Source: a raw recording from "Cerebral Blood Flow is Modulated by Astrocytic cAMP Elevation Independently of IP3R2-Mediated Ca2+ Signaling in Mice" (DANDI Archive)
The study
The authors ask whether a rise in cAMP in mouse cortical astrocytes, which wrap the brain's blood vessels, changes vessel diameter, and whether that needs calcium release through IP3 receptor type 2 (IP3R2). Astrocytes express bPAC, a bacterial enzyme that makes cAMP under blue light, delivered by AAV.

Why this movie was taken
It is one of a collection comparing IP3R2 knockout and wild-type mice given blue light; it was not chosen for what it shows and may be uneventful. An awake female IP3R2 knockout, 14 weeks, is filmed over somatosensory cortex with a one-photon macroscope. Astrocytic Pink Flamindo brightens as cAMP rises; vessels are dark and single cells are not resolved. Left: fluorescence, fixed contrast. Right: smoothed change from the first 18 s (mid-grey none, white brighter, black dimmer; ±12%). Blue light: 18.9 to 19.9 s; the even flash then is light leaking into the camera. The clip is an excerpt, 0 to 119.2 s, 150 frames about 0.8 s apart, each averaging four raw frames. Motion and bleaching are uncorrected; blood volume, movement and bleaching also alter brightness. Scale unknown; the view may be rotated or mirrored.

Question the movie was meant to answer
Does the astrocytic cAMP signal change after the blue-light pulse in a mouse lacking IP3R2, and if so, where, when and for how long?

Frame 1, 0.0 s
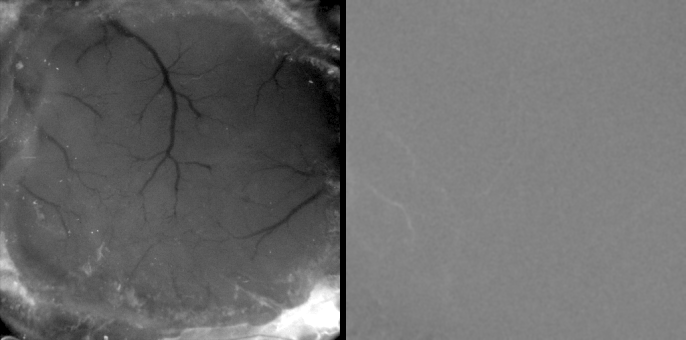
The astrocytes of this awake mouse's somatosensory cortex tile the tissue and press their endfeet onto its vessels, a position from which they could influence vessel tone. They make cAMP with their own adenylyl cyclases, usually when Gs-coupled receptors sense transmitters such as noradrenaline, and phosphodiesterases break it down. Here bPAC adds a light-driven source that bypasses those receptors. Because IP3R2, the main route for calcium release from astrocyte stores, is missing, the pulse asks whether cAMP still rises without it; vessel diameter is the downstream readout.

For now the cortex is at rest, before any blue light. Pink Flamindo gives a diffuse glow pooled from many astrocytes, and haemoglobin in the branching surface vessels absorbs light and leaves them dark. The change map is almost uniformly mid-grey, so astrocytic cAMP sits near its baseline average across the window. The exceptions are thin, slightly brighter lines along a few vessels, clearest on small branches near one edge. Those vessels probably hold a little less blood, or are slightly narrower, than their average over the first 18 s, as spontaneous vasomotion would produce; a small brain shift could look similar. Lines confined to vessels are poor evidence for a local cAMP rise.

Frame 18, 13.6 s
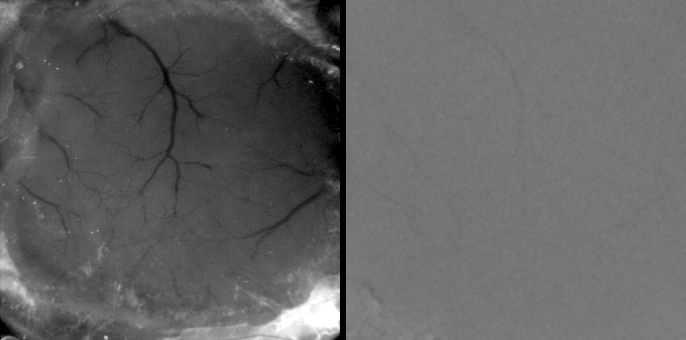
The astrocytes stay near their resting cAMP level, with no patch of parenchyma gaining Pink Flamindo signal before the blue light. What fluctuates is mostly the blood. The small branches that were bright in the change map lose that contrast within about 2 s, then the same branches and the large central vessel turn faintly dark, fade, and darken again, as they are at 13.6 s. The tissue between them dims slightly at the same moments. Vessels across the window varying together, with reversing sign, fit small changes in blood volume, as haemoglobin absorbs more light when vessels fill. This supports the earlier vascular reading.

The cause is probably spontaneous vasomotion or arousal-linked vascular tone, which in awake mice often varies over seconds. Slight brain movement may add to it, since a paired light-dark edge appears at one window margin. A cAMP response will have to exceed this background and extend through the tissue between vessels.

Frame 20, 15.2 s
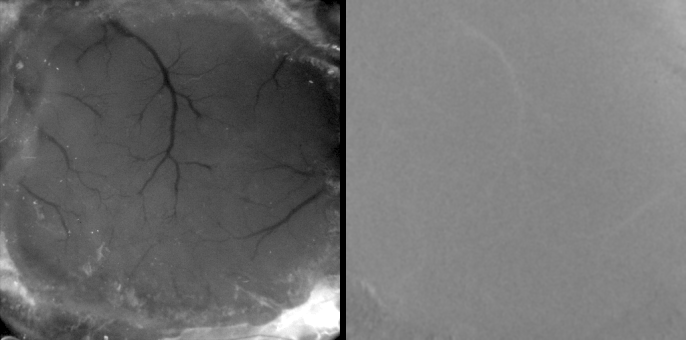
The cortex brightens almost everywhere within one frame, about 0.8 s, and still before any blue light, so bPAC cannot be the cause. At 14.4 s the vessel contrast has nearly vanished; by 15.2 s the tissue has gone from slightly below its baseline average to slightly above it, a swing of about 1.3% in the centre and nearly 2% toward one margin. The large central vessel and the one near the window margin brighten more than the tissue beside them, reversing their earlier darkening.

A brief fall in blood volume would unmask fluorescence in just this way, perhaps as arousal or movement constricts the vessels. The mouse may also have moved: contrast reappears at the window edges, and a dark corner brightens most, as a focus change or stray light could produce, although the vessel pattern is not yet displaced sideways. Astrocytic cAMP driven by noradrenaline builds over tens of seconds in other work (PMC6981284), so a genuine rise is less likely but not excluded.

My earlier criterion was too loose: spread through the parenchyma is not enough, and a cAMP response must also be larger and last longer than this.

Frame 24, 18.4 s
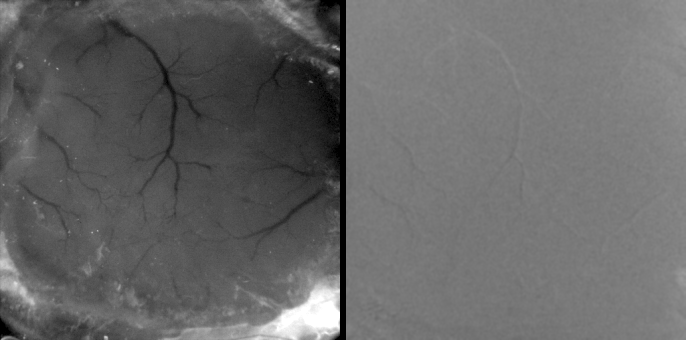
The astrocytes reach the blue-light pulse with no sustained cAMP rise. The parenchyma stays slightly bright for about 2.4 s, then drops just below its baseline average between 17.6 and 18.4 s. cAMP could in principle fall that fast only with very active phosphodiesterase, so this step, about as quick as the rise at 15.2 s, points to blood volume or movement instead.

The vessels support this. At 16.0 to 16.8 s the central vessel and its branches lighten, as if carrying less blood. By 17.6 s small branches near one margin have turned dark, and at 18.4 s more join them as the tissue dims, which fits vessels refilling after a brief constriction. The central trunk, however, stays light along much of its length, with dark edging beside it, so a small brain shift probably contributes and diameter cannot be read from these lines.

No light flash is visible yet, so this remains pre-stimulus background: swings of about 2% lasting a few seconds.

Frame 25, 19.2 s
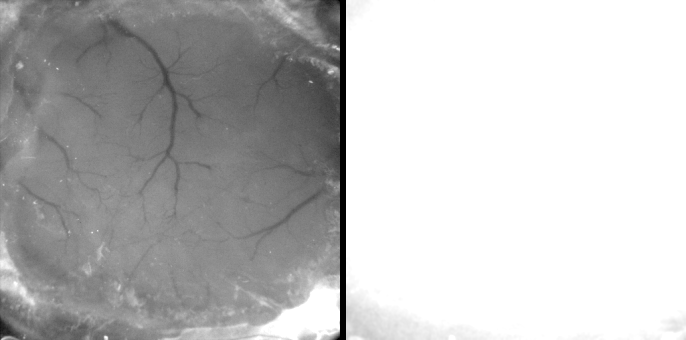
The blue light is on, so bPAC in the astrocytes should now be absorbing it through its flavin and starting to turn ATP into cAMP, without any receptor. From other work, bPAC activates quickly and stays active for seconds after light ends, so cAMP could keep building after the pulse until phosphodiesterases outpace synthesis.

None of that can be read yet. The cortex jumps past the top of the change scale within one frame, which fits light leaking into the camera. The signal also looks added rather than multiplied: blood-filled vessels lift along with the parenchyma and lose contrast, and the brighter tissue near one margin changes proportionally least. A Pink Flamindo rise would instead scale mainly with the sensor's own fluorescence.

The vessel pattern stays in place, with no obvious diameter change, though the flash hides small ones. The test begins once the leak ends: brightness that persists or builds above the roughly 2% background would support cAMP production without IP3R2.

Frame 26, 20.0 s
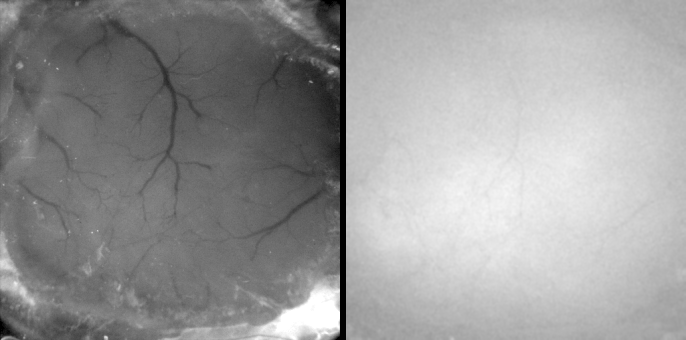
The astrocytes show the first signal that could be light-driven cAMP. As the pulse ends, Pink Flamindo stays roughly 8 to 10% above baseline over the centre and lower-middle cortex and less at the margins, well beyond the earlier 2% swings. bPAC has had about a second to make cAMP from ATP, a step that does not need IP3R2. Such a wide, graded rise fits many astrocytes responding together, perhaps most where blue light or bPAC expression is highest.

Leak alone explains this pattern poorly. Added light should raise dark vessels and the dark corner proportionally most, yet the central vessel and several branches now rise less than the parenchyma. A little more blood could also produce that; no clear diameter change is visible.

The timing still demands caution: this averaged frame may include the pulse's tail, and blue light can briefly brighten mApple-based sensors such as Pink Flamindo without cAMP. Either contribution should fade, so persistence or growth would favour cAMP.

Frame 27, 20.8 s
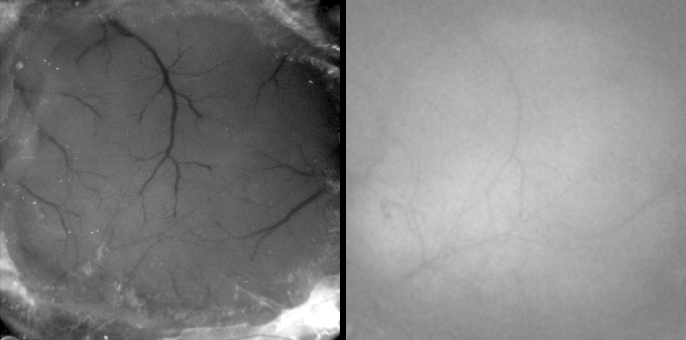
The astrocytes keep most of the centre-weighted signal, but a fast, even component has gone. Within 0.8 s brightness falls by about 3 to 4% everywhere, leaving roughly 6 to 7% above baseline in the centre and lower cortex and about 1 to 3% at the margins. The fall is proportionally at least as large in the dark corner as where the response is strongest, so it was probably the pulse's tail still reaching the camera; blue-light brightening of the sensor should have followed the sensor instead. The 8 to 10% at 20.0 s therefore overstated any cAMP rise.

What remains is centred on the cortex and well above the earlier swings, as cAMP made by bPAC without IP3R2 would be. In another mApple-based sensor in vivo, blue-light brightening fades with a time constant near 0.5 s (PMC11095934), so only a small remnant of it should persist now.

Vessels now lag the parenchyma more clearly, including a thin one crossing the lower cortex that is as distinct in the change map as the large trunk. This could mean vessels filling, but nonsensor light over vessels would give the same lag whenever tissue sensor brightens, and no widening is measurable.

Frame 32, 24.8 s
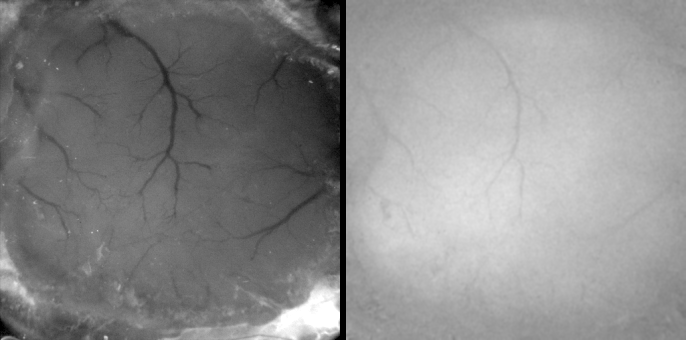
The astrocytes appear to hold most of their light-driven cAMP already, and what grows here is mainly brightness shared by the whole field. From 21.6 to 24.8 s Pink Flamindo climbs from about 5 to 6% to 7 to 8% above baseline in the centre and lower cortex. The margins, which responded far less at first, gain almost as much, about 1.7% against 2.0 to 2.3%. More cAMP should add most where the response is strongest. Instead, the centre's excess over the margins stays near 3.5 to 4%, about where it stood at 20.8 s. That fits bPAC synthesis and phosphodiesterase removal coming into balance early; in neurons, bPAC-driven cAMP currents peak about 1.2 s after light (PMC8522238).

The persistence is the stronger evidence. Pulse light and sensor brightening should have faded, so a centred excess holding for over 3 s makes cAMP without IP3R2 plausible. Its shape probably reflects light delivery or expression, but single cells are not resolved.

Blood probably supplies the shared rise. Vessels stand out at 21.6 s, almost vanish by 23.2 s as the tissue brightens, and return by 24.8 s, when a slight displacement sharpens their edges. A small cAMP gain could be hidden within it. No diameter change is clear.

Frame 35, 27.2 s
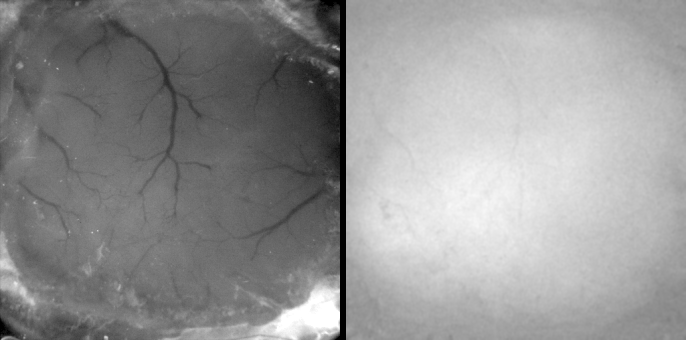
The astrocytes hold their cAMP signal about 7 s after the blue light ended, while the whole field brightens further. Pink Flamindo climbs from roughly 7 to 8% to 9 to 10% above baseline in the centre and lower cortex, but the increase is almost as large where the response is weak, about 1.1 to 1.6% in the upper cortex and outer margins. The centre's excess over the margins reaches only about 4.2%, against 3.6% at 20.8 s. Light-activated bPAC relaxes over roughly ten seconds, and the cAMP current it drives in neurons takes about 10 s to halve (PMC8522238), so continued synthesis could be matching phosphodiesterases, with at most a small further gain. None of this requires IP3R2.

The climb is uneven. At 25.6 s the central trunk shows a paired light-dark edge as the brain shifts very slightly. The tissue then brightens most by 26.4 to 27.2 s, after vessel contrast almost disappears, so a fall in blood volume probably supplies most of that step.

Vessels now brighten by nearly the same proportion as the tissue, as expected if sensor light scatters over them while their blood content stays near or slightly below baseline. The trunk keeps its width, so neither sustained dilation nor constriction is evident.

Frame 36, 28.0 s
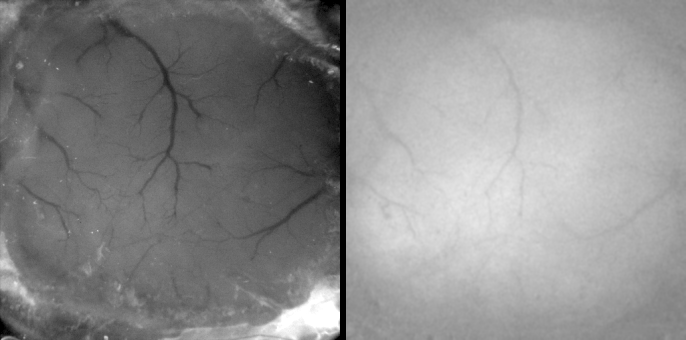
The vessels probably take on more blood over this 0.8 s, and the astrocytic signal dips with them. The central trunk and its daughter branches, the small branches near both margins and the thin vessel crossing the lower cortex all darken together in the change map. They appear mostly as single dark lines without a bright partner, which fits added haemoglobin better than a brain shift. The parenchyma loses about 1 to 1.6% everywhere, as it would if its finer, unresolved vessels filled too.

A sudden drop in cAMP is therefore unlikely: Pink Flamindo remains about 7 to 8% above baseline in the centre and lower cortex, and the centre's excess over the margins is almost unchanged, still consistent with cAMP raised without IP3R2. This synchronous filling resembles the pre-pulse fluctuations, and no vessel measurably widens, so bPAC-driven dilation cannot be claimed.

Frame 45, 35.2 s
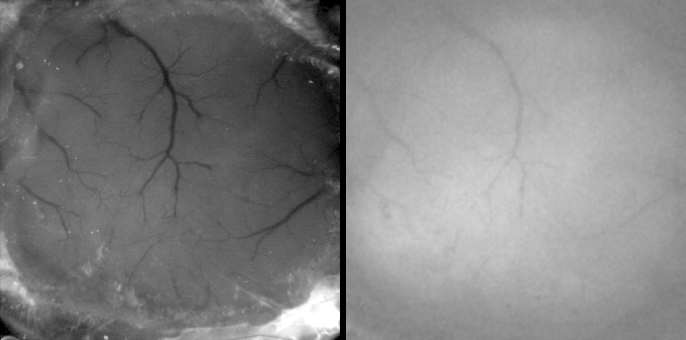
The astrocytes probably keep their added cAMP near a plateau; the dimming in this interval is mostly shared by the whole field. Pink Flamindo slips from roughly 7 to 8% above baseline in the centre and lower cortex to about 6 to 7%, but the outer margins lose about as much, roughly 1.4%. The centre's excess over the margins stays near 3.6 to 4%, and the lower cortex's near 4.3%, about 15 s after the pulse. Slow relaxation of bPAC could sustain synthesis against phosphodiesterases for this long, although a slowly unbinding or partly saturated sensor could also flatten the time course.

The vessels cycle over the top: their contrast strengthens at 28.8 s, weakens by 32.8 s and returns by 35.2 s. The parenchyma brightens slightly as they weaken and dims as they return, which fits blood volume moving the shared part of the signal. Bleaching, or early cAMP clearance in the weakly responding margins, could contribute to the small net loss. The trunk's width does not change, so the waxing and waning of vascular contrast still shows no lasting diameter response.

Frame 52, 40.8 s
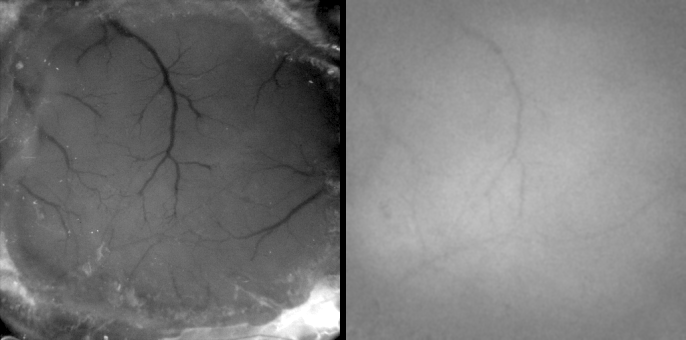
The astrocytes in the centre and lower cortex still hold their excess cAMP signal, while blood or a loss shared by the whole field moves the brightness beneath it. Pink Flamindo first rebounds by about 1%, to roughly 7% above baseline in the centre and lower cortex by 36.8 s, as vessel contrast nearly vanishes. It then falls to 4 to 5% by 40.8 s as vessels darken again. The outer margins fall by about as much, to only about 0.5% above baseline, so the centre's excess over them remains near 3.6% and the lower cortex's near 4%.

At 40.8 s the parenchyma is dimmer than at 35.2 s with similar trunk contrast. Surface blood therefore does not explain the whole shared fall. Fuller capillaries, bleaching, or cAMP clearing first at the margins, where less was made, could do so.

The vessels do not all follow one time course: branches near one margin darken by 40.0 s and then fade, just as the thin vessel crossing the lower cortex emerges. Sequential filling, perhaps arteries before veins, could do this; the brain shows no measurable shift here, but vessel identity is unknown. No sustained widening is visible.

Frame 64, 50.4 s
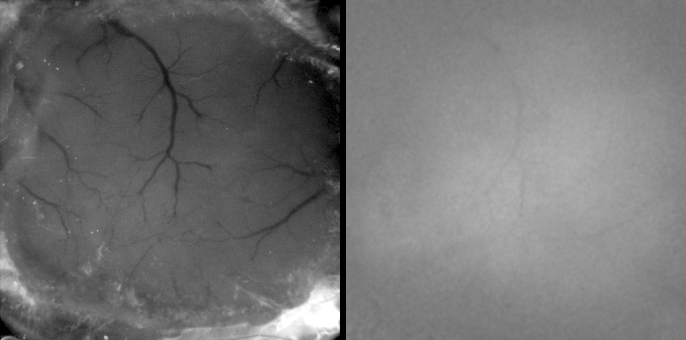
The astrocytes now begin a clear loss of cAMP signal, the first in which the strongly responding regions lose more than the margins. Pink Flamindo rebounds to about 5 to 6% above baseline in the centre and lower cortex by 45.6 s, when vessel contrast almost vanishes, then drops to about 3% by 50.4 s. Over the interval the centre's excess over the margins shrinks from about 3.6 to 2.7%, as phosphodiesterase clearance would produce once bPAC has relaxed in the dark.

The vessels help separate the two processes. Their return at 47.2 s fits renewed filling and explains part of the drop. By 50.4 s, however, the trunk is fainter than at 40.8 s and the thin lower vessel has largely disappeared, yet the parenchyma is dimmer. Surface blood therefore cannot explain the net loss, although bleaching or capillary blood could still contribute.

The decline is uneven. The lower cortex, among the brightest regions until now, loses about a third of its excess, from 4.1 to 2.6%, while the cortex across the central trunk loses only about a tenth. Faster local clearance, or less persistent synthesis, could cause this, but regional blood could too. The trunk keeps its width.

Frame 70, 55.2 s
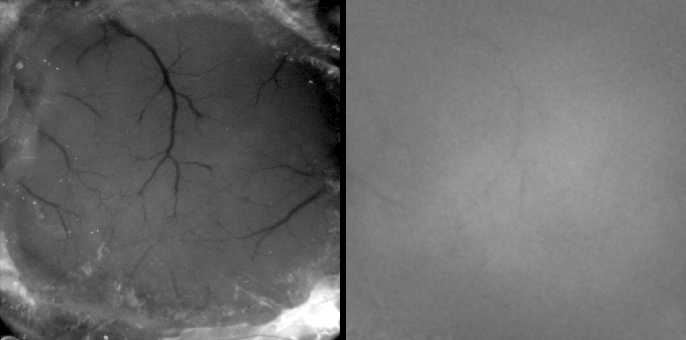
The astrocytes keep clearing cAMP, and a centred excess is still measurable about 35 s after the pulse even though blood now moves overall brightness by as much. Pink Flamindo brightens slightly to 52.8 to 53.6 s as trunk contrast almost vanishes, then falls within about 1.6 s to roughly 1.5 to 2.3% above baseline near the trunk. Some margins sit slightly below baseline, where bleaching or extra blood must contribute, because cAMP clearance alone would normally return the signal to rest. Measured against those margins, the centre still stands about 2.2% higher and the cortex across the trunk about 2.9%.

The steepest loss is in the lateral cortex, where a small branch near the margin darkens at 54.4 s and more clearly at 55.2 s. The branch and its surrounding capillaries probably fill together, as no displacement is measurable.

The lower cortex recovers only partly at 52.8 s and then falls again, so it continues to lose signal faster than the cortex across the trunk. That keeps regional differences in clearance or synthesis possible, although the vascular step exaggerates them here. The trunk keeps its width.

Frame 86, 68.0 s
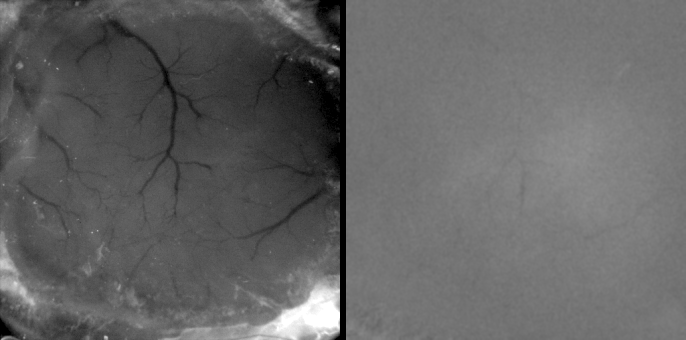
The astrocytes lose most of their remaining cAMP signal by about 48 s after the pulse, except beside the central trunk on the side nearer the dark corner. There Pink Flamindo still stands about 1.6% above the margins at 68.0 s, down from 2.9% at 55.2 s. The centre falls from 2.2 to 0.7%, and the lower cortex to about 0.3%. A gradual fall fits phosphodiesterase clearance finishing at different times in different regions.

Blood sets the route down. Overall brightness rises to roughly 2.5 to 3.3% above baseline at 61.6 s, as the upper trunk and several lateral branches turn bright in the change map. That fits a brief constriction or emptying of vessels, with less haemoglobin absorbing light, rather than renewed cAMP synthesis.

By 64.0 s those bright lines are gone and the parenchyma has dimmed sharply, probably as vessels refill; it dims a little more by 65.6 s, then holds. The margins recover at 61.6 s before falling about 1% below baseline again, so part of their deficit is reversible and probably vascular.

The vessels no longer match each other: one daughter branch stays dark while a small branch near the margin stays light. Local differences in filling could do this; no displacement or widening is clear.

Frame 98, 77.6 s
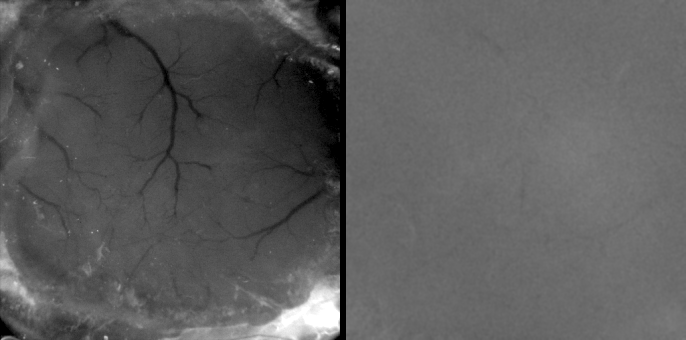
The astrocytes show no renewed cAMP production, and the last patch of the response is fading. Beside the central trunk, toward the dark corner, Pink Flamindo stands about 1.6% above the margins at 68.0 s and about 0.7% above them at 77.6 s, when even that region sits slightly below baseline and the rest lies 1.5 to 2% below. A little bPAC-derived cAMP may therefore linger there about 58 s after the pulse. Bleaching that spared this patch should have made it stand out more with time, so it explains the shrinking excess poorly.

Vessels drive the faster swings. At 69.6 and 76.0 s the central trunk and some lateral branches lighten as the parenchyma brightens, and by 71.2 and 77.6 s both reverse, fitting brief emptying and refilling. A cycle of about 3 s is quick for spontaneous vasomotion, so undersampled breathing may contribute, although no displacement is measurable.

Beneath this, both bright and dim phases drift downward, although surface vessels are not clearly darker. The last cAMP clearance, bleaching or fuller capillaries could explain this, while cAMP below rest is possible but untested. No vessel visibly changes width.

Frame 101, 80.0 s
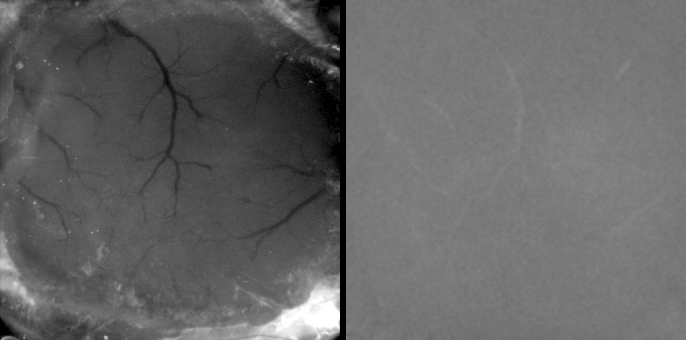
The vessels probably empty slightly together, uncovering Pink Flamindo signal that was already there; the astrocytes show no sign of renewed cAMP production. At 78.4 s a daughter branch of the trunk is still dark in the change map. By 79.2 s it has nearly faded, and by 80.0 s the central trunk, several lateral branches and the large vessel near one margin are light. The parenchyma gains only about 1 to 1.5%, mostly in the last 0.8 s, which fits less haemoglobin absorbing light. Slight constriction could do this, but no change in width is clear; the vessel pattern shows no measurable displacement.

A similar low-blood phase at 61.6 s left the centre roughly 3% above baseline; now the centre only approaches baseline and other tissue stays about 0.3 to 0.7% below. That slow loss beneath the blood fits the last cAMP clearance, bleaching, or both. The low at 77.6 s was therefore partly vascular, though blood in deeper capillaries remains unseen.

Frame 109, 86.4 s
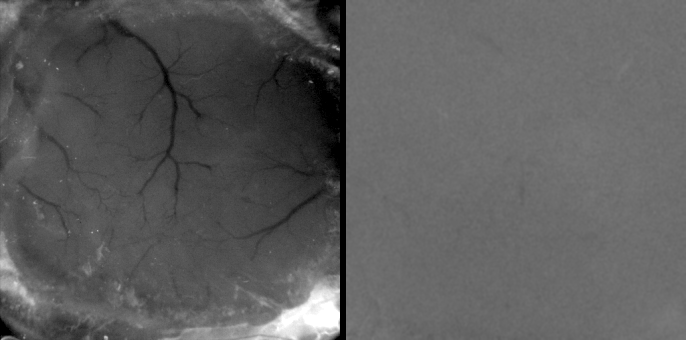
The astrocytes show no new cAMP response; blood refilling probably ends the brief bright phase. The trunk and lateral branches are lightest near 80.0 to 80.8 s, when the parenchyma also peaks near baseline. Both lose that brightness by 82.4 s, recover slightly at 83.2 s, then fade again. From 84.0 s the tissue settles about 1.5 to 2% below baseline, with almost nothing left of the brighter patch beside the trunk.

The vessels are not uniformly fuller. One daughter branch of the trunk is dark again from 82.4 s, weakest at 83.2 s, while a small lateral branch is briefly light at 82.4 to 83.2 s. Uneven filling could do this; no displacement or width change is measurable.

By 86.4 s the trunk is nearly neutral in the change map, yet the tissue is dim almost everywhere. Surface blood therefore explains this deficit poorly. The tissue was near baseline only a few seconds earlier, however, and bleaching cannot act and reverse that fast, so blood in deeper, unresolved capillaries is the likelier cause of the fall about 67 s after the pulse. Bleaching or cAMP below rest could underlie a smaller, steadier part.

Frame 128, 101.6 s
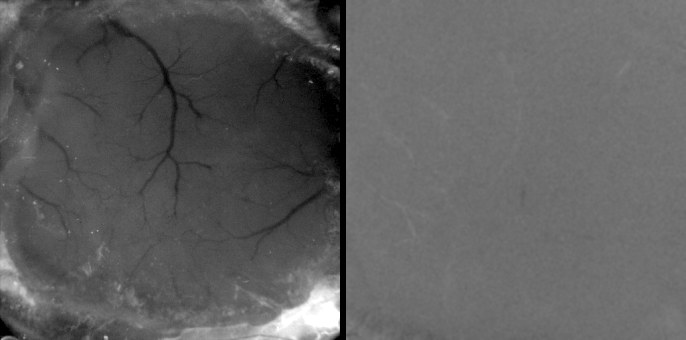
The astrocytes show no second cAMP rise up to about 82 s after the pulse, and blood accounts for most of what still changes. Pink Flamindo recovers from about 1.5 to 2% below baseline to about 0.8% below by 99.2 s, as the central trunk and a lateral branch lighten, then loses most of that by 101.6 s. This reversibility again points to vessels rather than bleaching.

At 101.6 s vessels and tissue part ways. Small lateral branches near one margin become light within 2.4 s, mostly as single lines, while the parenchyma dims. Those branches probably empty or constrict slightly, perhaps as deeper capillaries fill; no displacement is measurable. Dim tissue beside light surface vessels still leaves room for slow bleaching.

One segment of a daughter branch of the trunk stays darker than its surroundings, though faint at 91.2 and 99.2 s. The extra darkness is centred on the vessel, without a bright partner, so locally fuller blood fits better than displacement. Higher on the same branch, contrast has returned nearly to its pre-pulse level, so the change is local. Any widening is a fraction of a pixel and uncertain.

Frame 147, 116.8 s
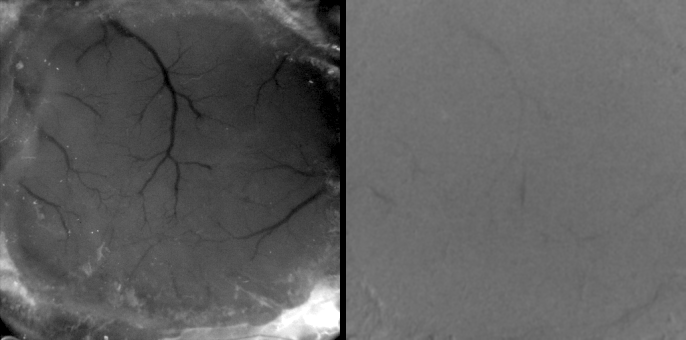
The vessels probably pass through a brief low-blood phase and then refill, with no sign of a new astrocytic cAMP rise up to about 97 s after the pulse. Vessels and tissue lighten from 108.8 s. The parenchyma comes nearest baseline at 109.6 to 111.2 s, and by 112.0 s the central trunk, most of its branches and the large vessel near one margin stand out as light lines. By 116.8 s the trunk and a lower-cortex vessel are slightly dark and the tissue is again about 1.5 to 2% below baseline.

Constriction, perhaps with arousal, would lower haemoglobin absorption this way. However, the mouse evidently moves: the pattern shifts by about a tenth of a pixel, the dark corner brightens most, and lasting texture appears at the window edges, so movement with stray or defocused light contributes. The trunk's width hardly changes.

The daughter branch's dark segment gains a light edge at 112.0 s, as displacement of a vessel would produce. That edge comes and goes with the shift, whereas the darkness was present before it, while the brain was still, so displacement does not explain its persistence; locally fuller blood remains likelier. The tissue's recovery also shows that bleaching cannot account for the whole deficit.

